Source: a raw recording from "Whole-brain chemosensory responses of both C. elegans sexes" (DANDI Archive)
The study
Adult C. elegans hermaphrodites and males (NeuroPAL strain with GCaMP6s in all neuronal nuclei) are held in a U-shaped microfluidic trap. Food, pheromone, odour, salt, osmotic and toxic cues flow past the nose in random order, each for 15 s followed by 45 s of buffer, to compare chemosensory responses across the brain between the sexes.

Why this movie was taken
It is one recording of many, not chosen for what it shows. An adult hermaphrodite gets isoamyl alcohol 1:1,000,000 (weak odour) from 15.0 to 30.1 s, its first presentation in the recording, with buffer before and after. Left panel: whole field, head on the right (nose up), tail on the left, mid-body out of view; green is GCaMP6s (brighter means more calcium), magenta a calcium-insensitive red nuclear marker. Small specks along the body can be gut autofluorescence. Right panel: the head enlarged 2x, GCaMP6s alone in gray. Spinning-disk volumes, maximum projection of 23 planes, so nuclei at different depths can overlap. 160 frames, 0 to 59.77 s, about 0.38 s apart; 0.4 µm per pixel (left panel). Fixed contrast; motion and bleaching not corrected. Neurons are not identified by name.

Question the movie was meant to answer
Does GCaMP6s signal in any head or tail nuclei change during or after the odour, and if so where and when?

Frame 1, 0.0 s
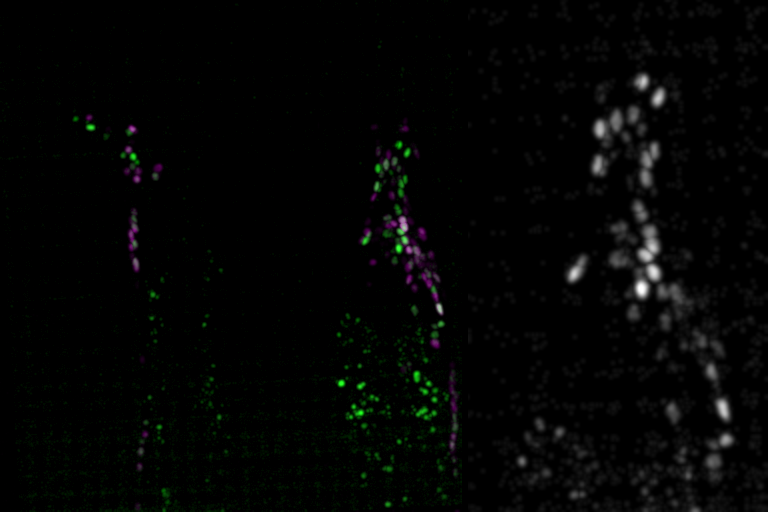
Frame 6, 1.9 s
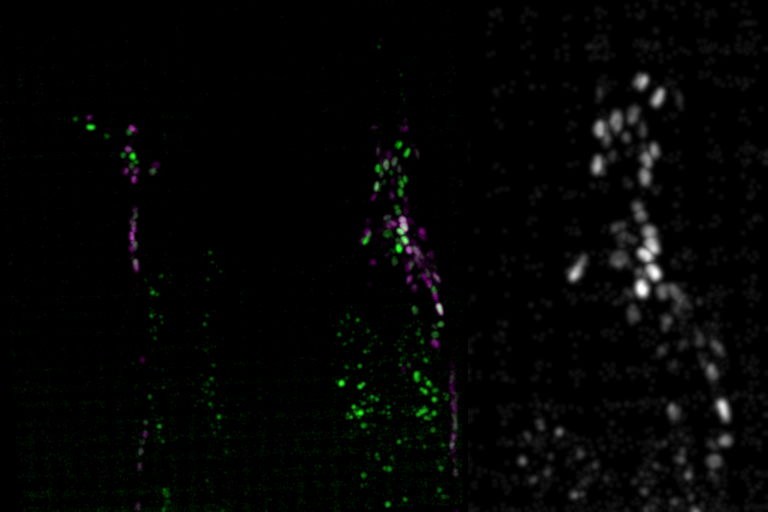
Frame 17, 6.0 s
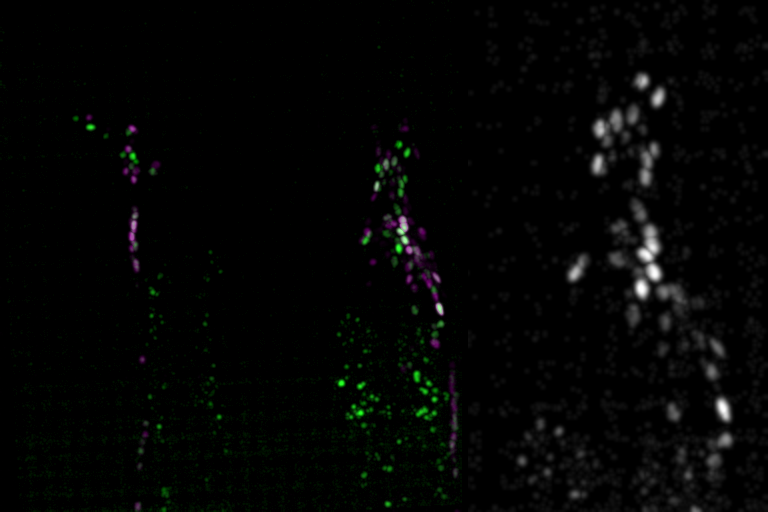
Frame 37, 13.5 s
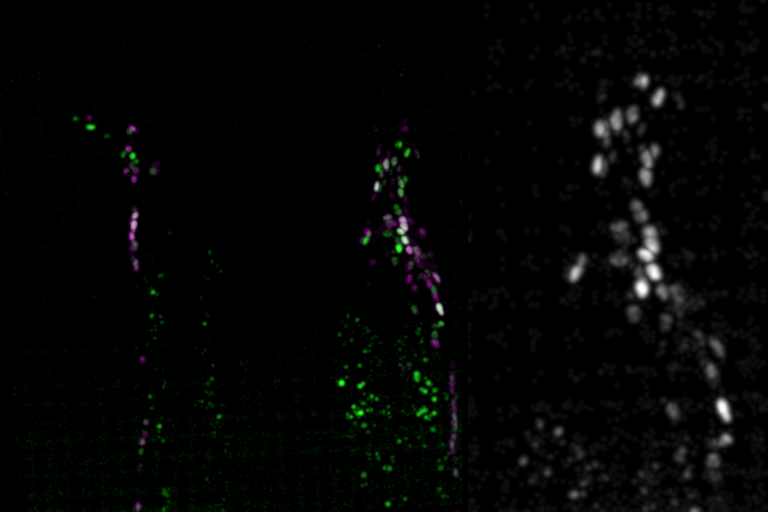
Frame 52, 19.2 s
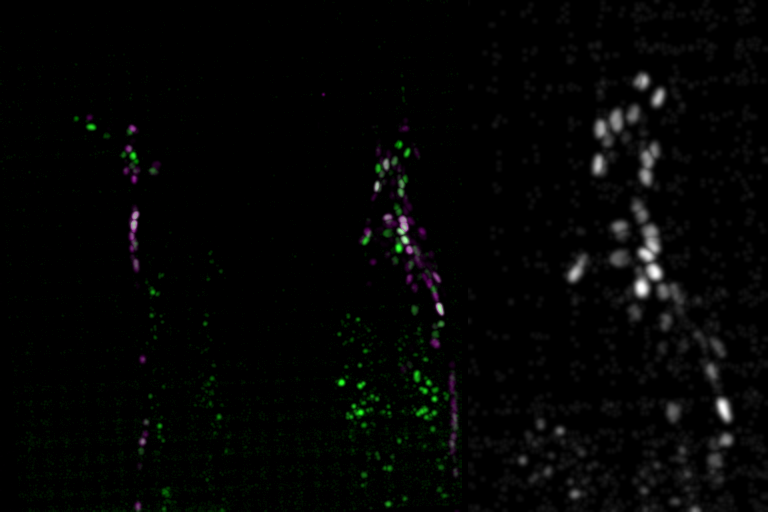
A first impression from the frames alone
The supposedly calcium-insensitive red marker follows the activity cycle, often more strongly than GCaMP6s. Seen: the tail row in the red-marker channel brightens before 15 s, dims around 30 to 43 s and brightens again by 51 to 60 s, and the opposed nuclei change the other way. Immediate neighbours stay flat, so motion does not explain it. Inference: simple leakage of GCaMP into a static red channel should dilute the change, not exceed the one in the GCaMP channel. This points to exchanged or mixed channels, or to a static component in the channel labelled GCaMP6s. If so, the grayscale head panel could under-report calcium and green-to-red ratios would cancel real activity.

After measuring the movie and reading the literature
"Red marker" channel follows nerve-cell activity
In six of six of these worm movies the colour labelled as an unchanging red marker rises and falls with nerve-cell activity, on the whole somewhat more strongly than the colour labelled as the calcium sensor, so the two channels were probably swapped, mixed or mislabelled, though the raw file's filters could not be checked.

What could not be tested comes first: filters, lasers, raw channel order and the authors' traces were unavailable, and the paper was not found. The cause is therefore inferred.

Neurons in this trapped worm swing slowly between states. A tail row, several cord nuclei and part of the head trail are active early, quiet around 30-43 s and active again after 50 s; a few do the reverse. This cycle is plain in the channel labelled calcium-insensitive. Single nuclei drop about two- to four-fold (y237 x132: 14.0, 4.9, 13.6), an opposed one rises (y466 x139: 2.3, 6.2, 2.0), and neighbours stay flat. Drift is at most 0.4 px, so motion does not explain it. Over six movies, 141 of 279 nuclei fall below half of their magenta peak and 54 below a quarter. A bright static marker cannot do that.

'Often more strongly' is a tendency. With a selection that favours neither channel, magenta has the larger fractional change in 11 of 15 nuclei here and 84 of 131 over six movies (p=0.0016, treating nuclei as independent, which they are not). In one movie green leads, 5 of 12 for magenta, and in another it is 12 of 23.

Picked nuclei also step at the cue in magenta: isoamyl alcohol 11.0, 24.3, 10.2; food 5.3, 46.7, 13.7; sorbitol 9.1, 35.9, 17.5, before, during and after. These are maxima from one presentation each, so they illustrate rather than prove.

I think magenta is mainly GCaMP6s and green another band with weak bleed-through and static light: about 80%. Several measurements disagree. A third of coupled nuclei (31 of 91) have a negative green intercept, 47 of 131 change more in green, and half the nuclei never go dark in magenta. A real red marker with very strong bleed remains possible, about 14%. Photoconverted GCaMP, the nearest known case (PMC4575167), is less calcium-sensitive in red than green and fits poorly.

Could processing make it? Maximum projection stacks nuclei from different depths, and can add a static green offset or mix neighbours; it cannot darken an isolated magenta nucleus. The magenta display is capped at 165 of 255, which hides signal. Exchange of the planes at rendering is possible and is part of the leading explanation.

The grey head panel copies green (r 0.98) and so under-reports some nuclei (0.48 against 1.10 at y186 x376) but not all. Green-to-red ratios would cancel much of the activity; that is inference. This is a data-handling matter with no new biology.

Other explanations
1. A truly mixed channel: a static red marker plus strong GCaMP bleed into it, about 14%. For: the channels co-vary, half the nuclei never go dark in magenta, and a third of coupled nuclei have a negative green intercept. Against: the 'bleed' would be 7-15 times its source in stored units (gain and exposure unknown, so not decisive), and 54 of 279 nuclei fall below a quarter of peak.
2. Green-to-red photoconverted GCaMP, about 1%. PMC4575167 reports red GCaMP3 changing 90% vs 220% for green; here magenta is the larger in 84 of 131. Not tested directly (no illumination data).
3. Focus or motion, <1% in the main movie: drift <=0.4 px, opposed cells, flat neighbours. Less firmly excluded in 20221014_m5 (2.9 px).
4. Rendering, projection or compression alone, about 1%. The magenta cap (165/255) flattens magenta peaks and works against the effect. Colour leakage would not make magenta rise 1.4 to 5.0 where green reads 0.00 (y206 x408).
5. Activity-dependent change of the red protein itself, about 3%; untested.

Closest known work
Nearest: PMC4575167, opened: GCaMP3/5/6 turn red under 450-500 nm light and stay calcium-sensitive. Same: a red calcium-following signal. Differs: red is less sensitive than green there.
PMC9518861, passages opened: two-channel correction assumes the reference channel holds only motion and noise. Differs: motion artefacts, not swapped channels.
PMC11228852, passages opened: NeuroPAL plus GCaMP6s worms carry tagRFP-T with tagBFP2, cyOFP or mNeptune; supports static fluorophores being present.
Left as new: only that these six renderings show it; no new biology.

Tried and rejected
Checks took magenta full scale as 255; checks found a cap at 165, so scales were corrected and capped nuclei dropped (13 of 56 in the main movie touch it). The comparison in checks chose nuclei by magenta change, which favours magenta (10/15 main, 55/91 over six); it was replaced by the symmetrical selection of a check (11/15 and 84/131). A check, uncorrected and including capped nuclei, gave magenta larger in only 38-67% of nuclei per movie. My earlier statement that gut granules contrast about 20-fold with nuclei is withdrawn: a check gives gut-like spots green/magenta 1.8-2.6 in 5 movies and 0.77 in one, but those spots were selected by that ratio. Panel matching was inconclusive in checks and clear in a check. Derivative lag tests were inconclusive: peak at lag 0 in 4 of 6 nuclei, broad or displaced in 2. A check ran out of memory after three movies.

